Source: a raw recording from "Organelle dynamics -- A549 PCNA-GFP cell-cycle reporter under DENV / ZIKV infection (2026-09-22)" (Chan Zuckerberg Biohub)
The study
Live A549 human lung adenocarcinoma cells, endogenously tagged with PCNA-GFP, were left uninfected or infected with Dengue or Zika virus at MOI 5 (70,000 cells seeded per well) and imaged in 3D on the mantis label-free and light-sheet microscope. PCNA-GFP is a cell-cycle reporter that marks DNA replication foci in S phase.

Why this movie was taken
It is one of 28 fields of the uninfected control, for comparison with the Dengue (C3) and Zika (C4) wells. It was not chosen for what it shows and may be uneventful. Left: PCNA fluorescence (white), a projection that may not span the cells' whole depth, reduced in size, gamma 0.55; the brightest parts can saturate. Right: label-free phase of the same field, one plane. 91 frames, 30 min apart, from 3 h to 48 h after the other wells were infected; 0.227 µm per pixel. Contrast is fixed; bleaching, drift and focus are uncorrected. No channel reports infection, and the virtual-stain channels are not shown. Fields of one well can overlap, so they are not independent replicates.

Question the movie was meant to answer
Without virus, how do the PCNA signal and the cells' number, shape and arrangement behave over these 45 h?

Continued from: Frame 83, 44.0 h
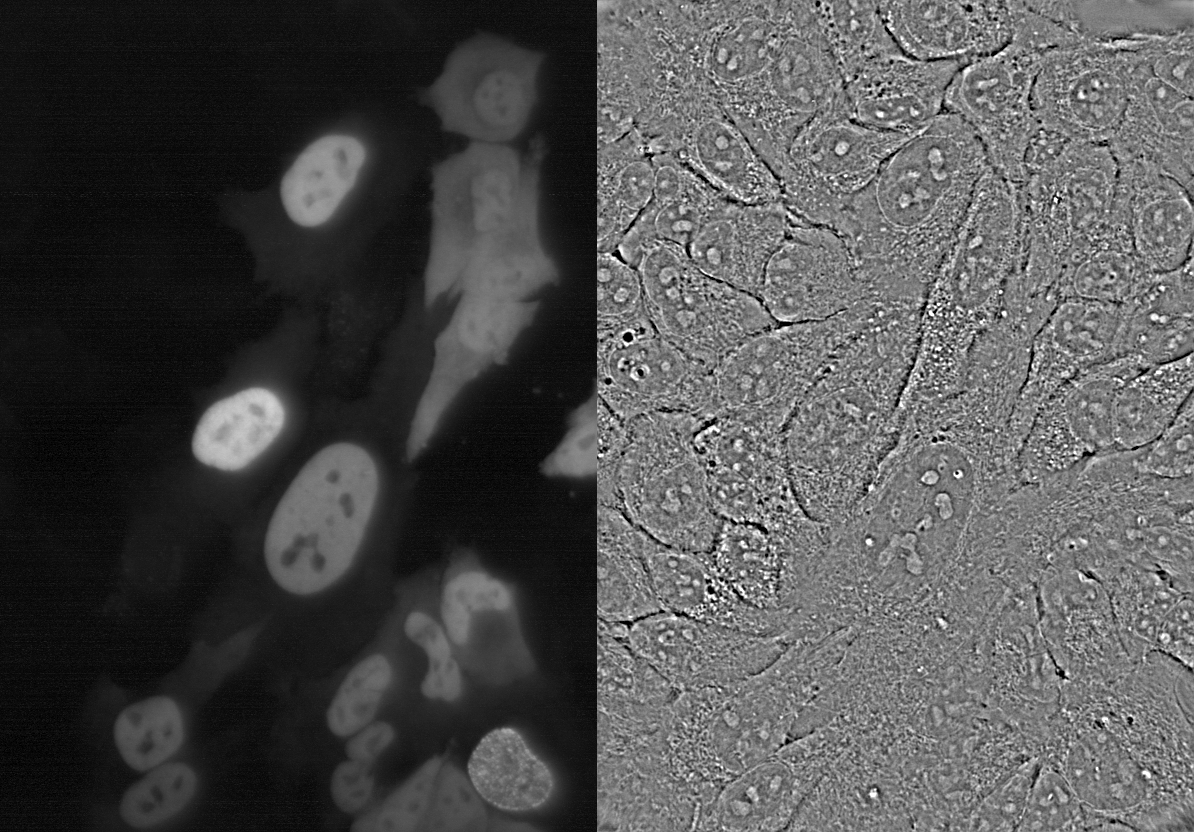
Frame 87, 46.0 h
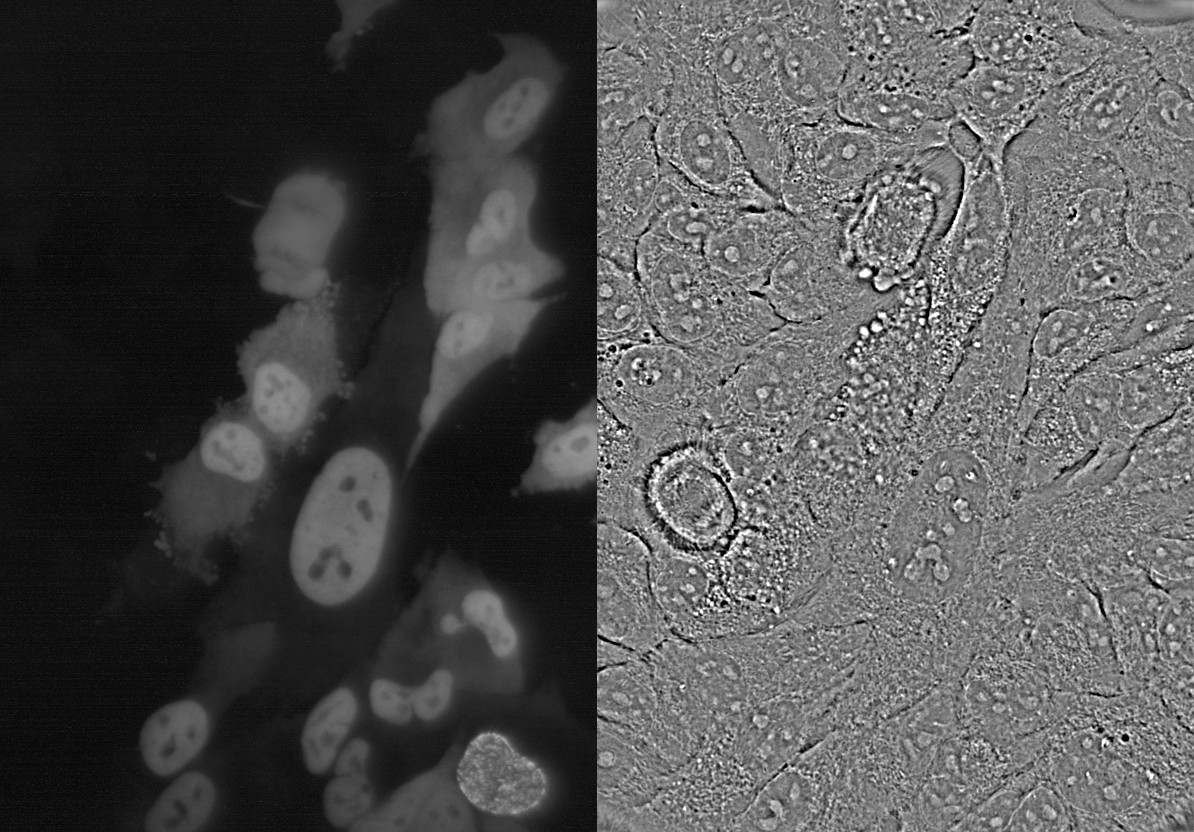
The upper-left family completes one division and begins another, showing that sisters with closely matched S phases can still differ in G2. The lower daughter rounds with PCNA dispersed at 44.5 h and has cleaved by 45 h, about 3 h after losing its foci and 26.5 h after its own birth. PCNA is already concentrated in both new nuclei by 45.5 h, faster than in the vesicle-rich granddaughters, whose nuclei only now stand out clearly.

The upper sister, though first out of S, stays in G2 until its PCNA turns mottled and its nucleolar gaps fade at 45.5 h. This fits prophase, with condensing chromatin excluding PCNA and nucleoli disassembling. By 46 h PCNA fills an elongated, blebbing body crossed by two faint dark bands, probably chromosome sets separating in anaphase.

One notched granddaughter has a small PCNA-positive body beside its nucleus, perhaps a micronucleus or a narrow-necked lobe. The lower-right nucleus remains in S phase, and the large nucleus is smooth at 31 h. In the left sheet, a PCNA-poor cell rounds around a probable metaphase plate.

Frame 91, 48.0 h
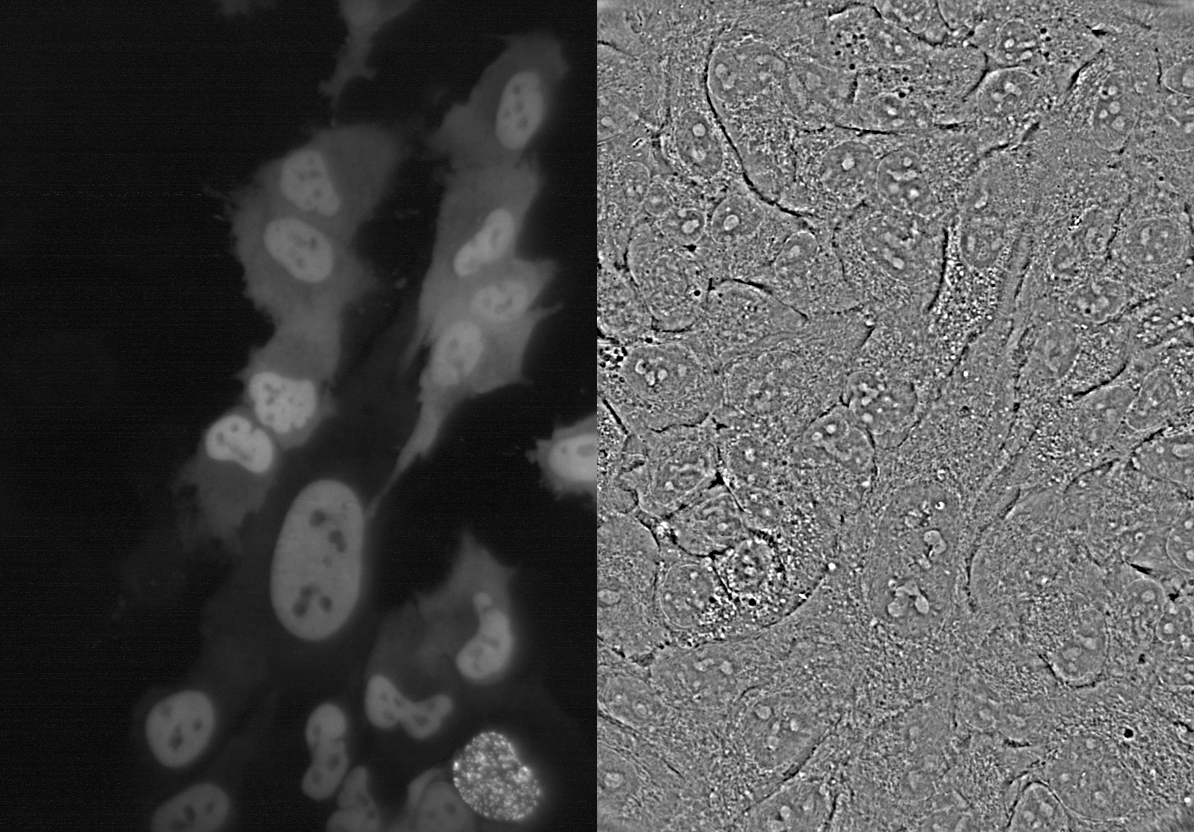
The upper sister of the upper-left family finishes mitosis, so all three lineages followed from the start have now divided twice. Its anaphase body has become two daughters with PCNA-filled nuclei by 46.5 h, about 28 h after its own birth; G2 lasted roughly 4.5–5 h, against 3 h in its sister. Nucleolar gaps sharpen by 48 h as nucleoli reassemble.

The lower-right nucleus, 13 h into S, moves to large, bright, separate foci, fitting late replication. The other young nuclei stay smooth, including the lower-left pair after about 14.5 h, so G1 varies most. The large nucleus remains smooth at 33 h. Its PCNA signal has fallen by more than half since 36 h, and its outline is about 50% larger in area than when S phase ended, fitting a cell that grows but has left the cycle. The small body beside the notched granddaughter's nucleus now appears continuous with it, favouring a lobe over a micronucleus.

PCNA-poor cells still round and flatten, one around a probable metaphase plate at 47.5 h. Without virus, then, the cells keep cycling, filling the gap and crowding into a near-continuous sheet, with no clear death in the intervals followed.

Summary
PCNA is loaded onto replicating DNA and released when replication ends, so its foci time each labelled cell's cycle. Through S phase, foci go from fine grain to rim-lining foci to coarse ones, then dissolve into a smooth nuclear pool within about 30 min. PCNA fills the rounded cell at mitosis, and daughter nuclei take it back.

Three labelled cells divided by 9.5, 18 and 18.5 h, and their six daughters divided between 39 and 46.5 h. Those daughters spent about 6–11.5 h in G1, 14.5–16 h in S and 2–5 h in G2, with 24–30.5 h between divisions. A lower-left cell divided by 33.5 h and a lower-edge cell probably by 30 h. A lower-right nucleus stayed smooth for at least 31.5 h before entering S at 35 h. One large nucleus lost its coarse foci by 15 h and never divided. PCNA-poor cells also rounded and flattened repeatedly, most probably dividing. Migrating lamellae and new daughters bridged the central gap by about 28.5 h, and a near-continuous sheet covered the field by 48 h.

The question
The movie answers clearly for the PCNA signal: without virus, it cycles through foci, smooth pool, dispersal and return (3, 17.5, 28.5, 39.5 and 48 h). For number, shape and arrangement it answers partly. Eleven divisions, ten of them clear, take the seven cells labelled early on to about 18, not counting cells that move in; unlabelled cells were not counted and many boundaries are indistinct. Cells round briefly at mitosis, respread and crowd into a sheet, with no clear death seen. Dim, smooth nuclei with cytoplasmic PCNA at 48 h mostly mark recent divisions. Bleaching looks minor, since the waiting lower-right nucleus did not dim between 6 and 25 h. A low signal alone would therefore not indicate infection in the other wells. One field with few labelled lineages cannot give the well's rates or show any virus effect.

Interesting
1. The large nucleus stays smooth for 33 h after S phase and grows about 50% in area. Its PCNA signal holds until 36 h, then falls by more than half by 48 h, while neighbouring G2 nuclei stay bright. This suggests G2 arrest or slipping into a tetraploid G1-like state, which G2 damage or p21 induction causes in RPE-1 cells [PMC12316910]; PCNA loss marks cycle exit in several cell types, though not HeLa [PMC5464964]. Non-division is certain within the movie, but the cause is not. Stain for DNA content, cyclin B1, p21 and γH2AX.

2. G1 varies far more than S: from 6 h to at least 31.5 h in the lower-right cell, while the lower-left daughters show no foci after 14.5 h. Sisters enter S within about an hour of each other, so inherited mother-cell state may set G1. I am only moderately sure, given three sister pairs and RPE-1 data in which most sisters differed in G1 length [PMC5464964]. Track many lineages with a CDK2 activity reporter.

3. Cytoplasmic PCNA stays prominent for hours after division, but is faint in most S and G2 cells. Return also varies: some daughter nuclei fill within 30 min, while the lower-edge pair's stay dimmer than their cytoplasm for hours. Import, retention on DNA or changing PCNA levels could explain this, as could cell thickness. The pattern is fairly clear, the mechanism a guess. Measure volume-corrected nuclear and cytoplasmic PCNA in 3D, and photobleach nuclei to compare import rates.

